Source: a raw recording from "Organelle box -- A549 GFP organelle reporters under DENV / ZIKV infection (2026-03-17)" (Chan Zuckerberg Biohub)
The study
Live A549 human lung adenocarcinoma cells, each well carrying one GFP-tagged organelle marker (NPM1, H2BC21, ACTB, SLC3A2 or G3BP1), were imaged in 3D every 6 h on a spinning-disk confocal in dengue-infected, Zika-infected and two uninfected control wells.

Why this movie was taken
It is one of 9 dengue fields with the ACTB marker, all from well C3; 8 Zika and 18 uninfected fields share the marker. The collection compares organelle reporters across these conditions; this field was not chosen for what it shows. Left panel: GFP-tagged ACTB (actin cytoskeleton), maximum projection that may not span the cells' whole depth, gamma 0.7, brightest parts may saturate. Right panel: label-free phase of the same field, one plane, reconstructed from brightfield. Both are grey; 0.353 µm per pixel. Five frames at 0, 6, 12, 18 and 24 h after the first; filming began a few hours after virus was added, dose not given. No channel reports which cells are infected. Cells can move, divide or detach unseen between frames. No correction for bleaching, drift or focus was added. Fields of one well may overlap and are not independent replicates.

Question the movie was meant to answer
Do the GFP-ACTB signal, cell shape or cell number change over 24 h in a dengue-exposed well, and if so how and when, compared with uninfected and Zika wells?

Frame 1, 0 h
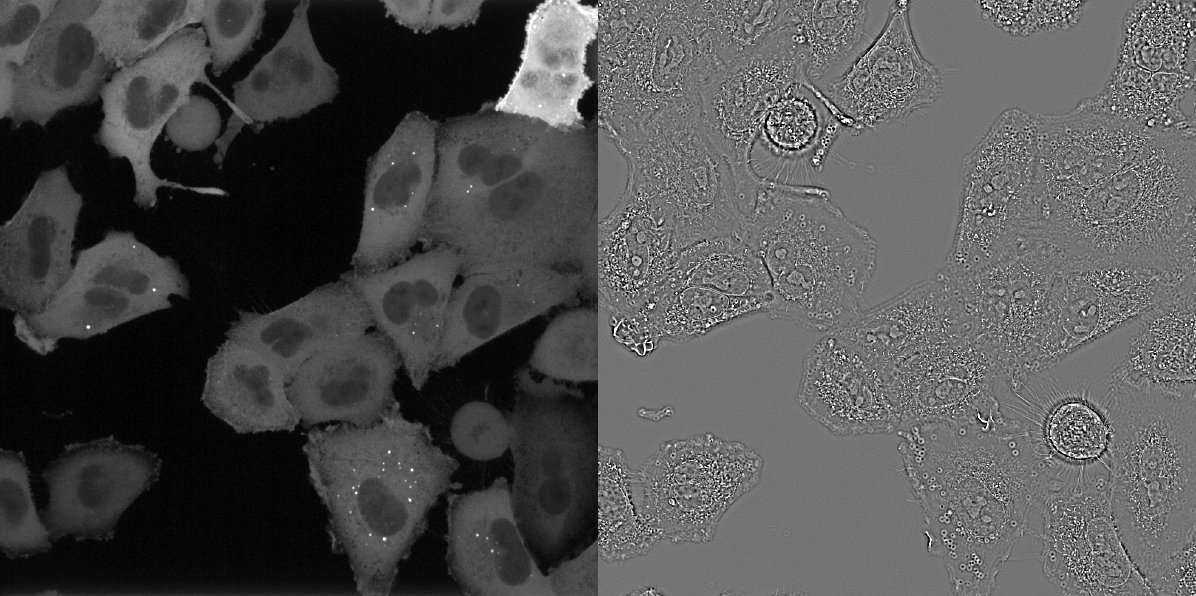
A549 cells are epithelial tumour cells that crawl, spread and divide by cycling actin between a soluble monomer pool and filaments at the cortex, protrusions and adhesions. GFP-ACTB reports both pools, so brightness alone does not measure filaments. In other work, dengue virus needs dynamic actin to enter and leave cells (PMC2930870), related viruses gather ER into perinuclear replication compartments (PMC10754076), and dengue progeny appear from about 16 h after infection (PMC10104377). The series asks whether that programme changes actin, shape or survival.

A few hours after virus addition, the population looks healthy: most cells are flat and attached in loose islands. The gaps look larger in GFP than they are, because at least two flat cells on the left side carry almost no GFP-ACTB and one of them already links the left cluster to the central island. Elsewhere much of the GFP-actin is diffuse in cytoplasm and weaker in nuclei, suggesting a large soluble pool, while ruffled, spiky margins show local assembly and stress fibres are scarce. Two round cells lack a nuclear shadow and trail retraction fibres, and one holds a small GFP-poor centre, probably its chromosomes; both are probably in mitosis rather than dying. Several nuclei are lobed or paired, and one brighter neighbouring patch probably expresses more reporter. Bright cytoplasmic puncta in some cells may be actin-coated vesicles or reporter aggregates; nothing ties them to infection.

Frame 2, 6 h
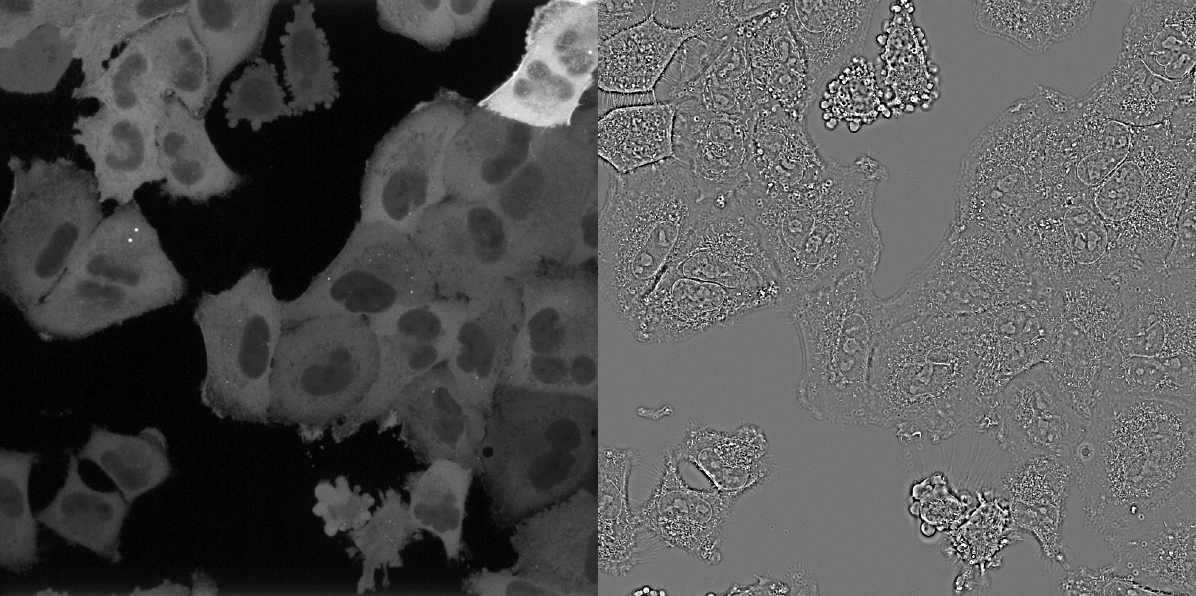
The population is still growing and rearranging, and cortical contraction is strong in a few cells. Both round cells are gone and no round remnant remains, which fits the mitotic reading, though the 6 h gap hides the divisions. A flat cell in the lower-left group has also been replaced by two cells parted by a thin arched gap, probably another division. Two new pairs of small, blebbing cells now lie about where a triangular cell and the large puncta-rich cell had spread. Blebs form when cortical contraction drives cytoplasm outward where membrane detaches from cortex. Division fits both. The upper two cells show clear nuclear shadows and together cover about the same area as the triangular cell, roughly 1000 against 900 µm², so they are probably daughters already in interphase. The lower two show no clear nuclear shadow and may have left mitosis more recently. Early apoptosis would also bleb and is not excluded.

At the upper left, two sharp-edged polygonal cells have pulled apart and stay tethered by retraction fibres. Neither shows a nuclear outline, so they may be rounding for mitosis; one carries GFP-actin and the other almost none, so they are unlikely to be sisters.

Elsewhere cells have spread into gaps, making the central island more continuous, with ruffles at its free edge. Actin remains largely diffuse and the bright puncta are fewer, so these bodies are transient, diluted or displaced. Nothing here is specific to dengue.

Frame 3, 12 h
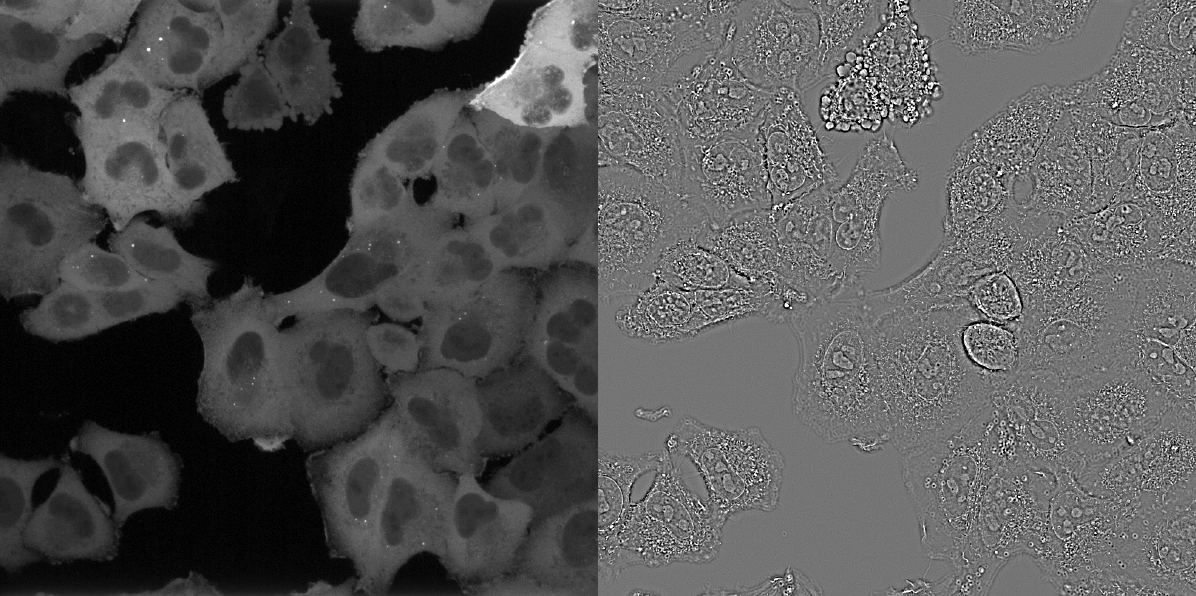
The two blebbing pairs differ in how fast they respread. Where the lower pair sat, broad, flat cells with smooth nuclei and thin ruffled margins now join the central island, as expected if daughters finished cytokinesis and respread as their cortical tension fell. The upper pair is still crowded with blebs in phase, but it is not shrinking: its two cells now touch, keep clear nuclear shadows and cover about a fifth more area than at 6 h. That is slow spreading with the cortex still contractile, and it argues against cells collapsing in apoptosis. Six hours or more of blebbing is long for simple mitotic exit, so a stress or weak membrane-cortex attachment may add to it. In an uninfected well of this series, attached cells also carry dense blebs, so the state does not need dengue.

Division probably continues elsewhere: two small, sharply bounded cells lie side by side within the island, near where a cell with paired nuclei had been, and four smaller cells have replaced the patch with two nuclei at the left. The sharp-edged polygonal cells of the upper left are gone; flat cells with clear nuclei lie there. In the upper gap, GFP-poor cells with nuclei side by side span between the clusters, so this gap is narrower than GFP suggests. GFP-actin remains mostly diffuse with ruffled edges, so there is no population-wide actin collapse.

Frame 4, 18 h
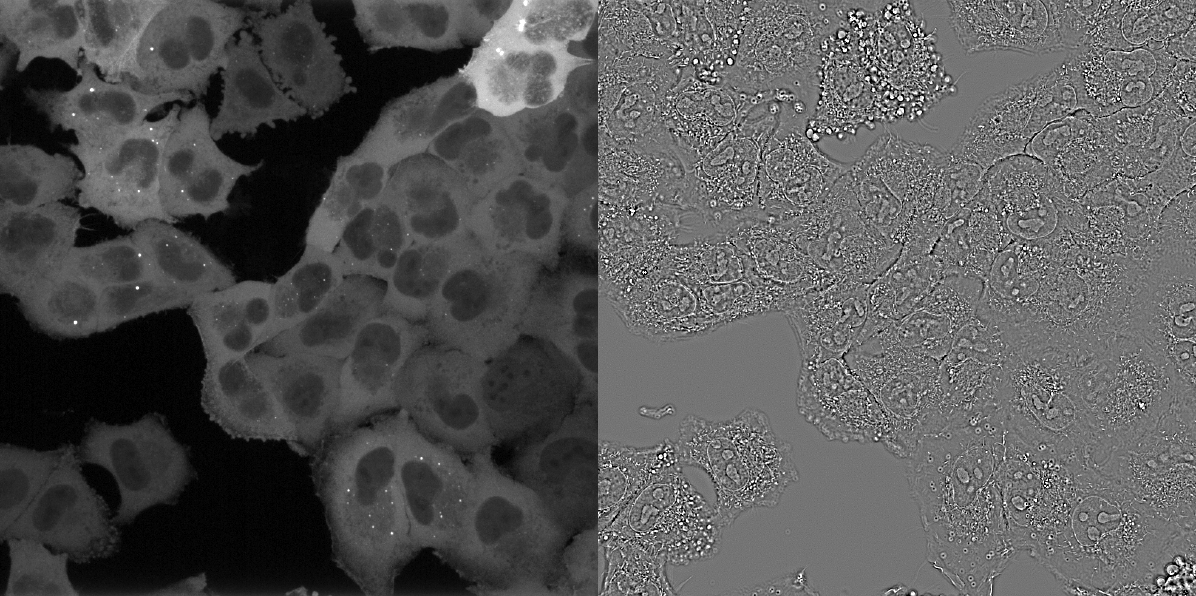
The islands are fusing into a near-continuous sheet as cells divide, spread and crawl. The two compact cells within the central island no longer stand out, probably flattened daughters; its internal gaps have closed and its GFP-bright cells now touch the left-hand cluster, which GFP-poor cells had already linked to it. GFP-actin stays mostly diffuse, with no sign of general cytoskeletal collapse, and the bright puncta that were scarce at 6 h are common again.

The upper blebbing pair is still alive: both cells are attached, keep clear nuclear shadows and have spread further, to about 1500 µm² from about 1200 at 12 h, while blebs still crowd their margins. Spreading and blebbing together suggest sustained cortical contraction or weak membrane-cortex attachment rather than apoptosis. Blebs also crowd the margin of a lower-left cell that was smoother at 12 h, a cell edge in the upper-left cluster and a cell at the lower-right border, so blebbing is no longer confined to one pair. Uninfected cells bleb this way too, so this spread cannot be credited to the virus.

Several nuclei curve around a granular perinuclear zone. In other work flaviviruses gather ER into perinuclear replication compartments (PMC10754076), which might press on a nucleus. However, lobed nuclei were present from the start, and uninfected cells show the same curved nuclei beside a grainy zone, so this shape alone does not report infection.

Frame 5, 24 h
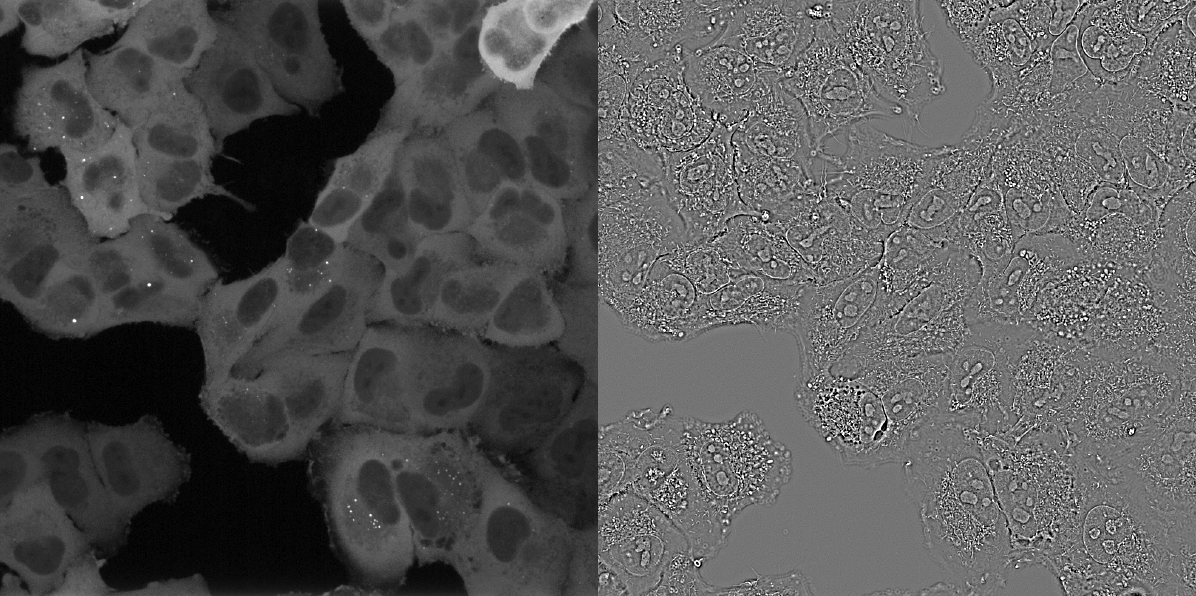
The upper pair has recovered from its long blebbing episode. Two dim cells in the same place, almost certainly that pair, now lie flat with broad margins and almost no blebs, so cortical contraction has probably eased and membrane has reattached to the cortex. The state was reversible, though its trigger is unknown.

Cells keep remodelling their edges. In phase the upper gap has nearly closed, filled mostly by cells with little GFP-ACTB. A brighter cell on its border has pulled back and left thin, actin-containing fibres; these lie over or beside the GFP-poor neighbours rather than on bare substrate. A bumpy, blebbed margin persists in the lower-left group, on the right-hand cell. At the central island's free edge, one cell is newly packed with refractile granules or vacuoles. GFP-actin is thinned out within the packed zone, as crowded organelles would do, but stays continuous around it, so the cell is intact and perhaps stressed. A second cell deeper in the island is also filled with coarse granules.

Across 24 h the sheet grew denser without actin collapse or widespread death. That does not exclude infection. Uninfected cells in this series also bleb and have curved nuclei, so neither feature marks dengue here; whether the coarse granules exceed normal A549 behaviour would need a count across many fields.

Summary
A549 cells grow by balancing adhesion and actin-driven protrusion against cortical contraction, and they round up to divide. At 0 h most cells are flat and two are round, probably mitotic. Both round cells are gone by 6 h, when two blebbing pairs and two sharp-edged, retracting cells appear. By 12 h flat cells occupy the lower pair's place, consistent with post-mitotic respreading. The upper pair, which together covers about the area of the single cell it replaced, blebs through 18 h while slowly spreading (roughly 1000, 1200 and 1500 µm² at 6, 12 and 18 h) and is flat by 24 h. Two compact cells inside the island at 12 h no longer stand out at 18 h. Probable divisions, with crawling and spreading, merge the islands into a denser sheet. GFP-ACTB stays mostly diffuse with ruffled edges throughout. Several flat cells carry almost no GFP, so the gaps are smaller than GFP suggests.

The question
The movie answers this partly. Cell number rises: GFP-visible cells go from about 30 to the high forties by rough count, including edge cells, and migration contributes. Cells cover about 73% of the field in phase at 0 h and 88% at 24 h. The three uninfected fields examined also filled in, to 86–96% from sparser starts. Shape changes locally: blebbing pairs at 6 h, one persisting to 18 h and recovering by 24 h, more blebbed margins at 18 h, and two coarsely granular cells at 24 h. Dense blebbing is present at every time in one uninfected field, so it is not a dengue sign. GFP-ACTB shows no population-wide redistribution. Its median inside cells falls about 10% by 24 h; one uninfected field falls about 14%, two others about 4%, and one further dengue and one Zika field about 15%, so bleaching, thinner cells or clone mix could explain it. Bright puncta dip at 6 h and return. I saw no widespread death. Whether any change is due to dengue is not answered, because infected cells are unmarked and few fields were compared. Late effects could also follow after 24 h.

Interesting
1. Prolonged, reversible blebbing (6–18 h, flat at 24 h) while the cells spread. It could reflect sustained myosin activity or weak membrane-cortex attachment after division or stress. The recovery is clear, the cell identity very likely, the cause unknown. Similar blebbing without virus points to A549 physiology or culture conditions. Faster imaging with a myosin reporter, ROCK inhibition and afterwards viral-antigen staining would test this.

2. Cells with little or no GFP-ACTB beside a very bright patch. The line may be mixed, or some cells may have silenced the reporter. Bright and dim cells also occur in uninfected wells, so the virus is not needed for it. I am confident of the heterogeneity, not of its origin. Genotyping sorted dim and bright cells, with total-actin staining, would separate these. GFP-based counts and areas miss such cells.

3. Granule-rich perinuclear zones, prominent at 18–24 h, some beside curved nuclei, and one edge cell packed with granules at 24 h. Curved nuclei beside grainy zones also occur in uninfected fields, so only the coarse granules remain a candidate change. Lipid droplets, lysosomes, vacuoles or viral membranes are all possible. I am moderately sure of the increase; focus could contribute. Organelle dyes plus NS3 or dsRNA staining, compared blind with control wells, would test it.

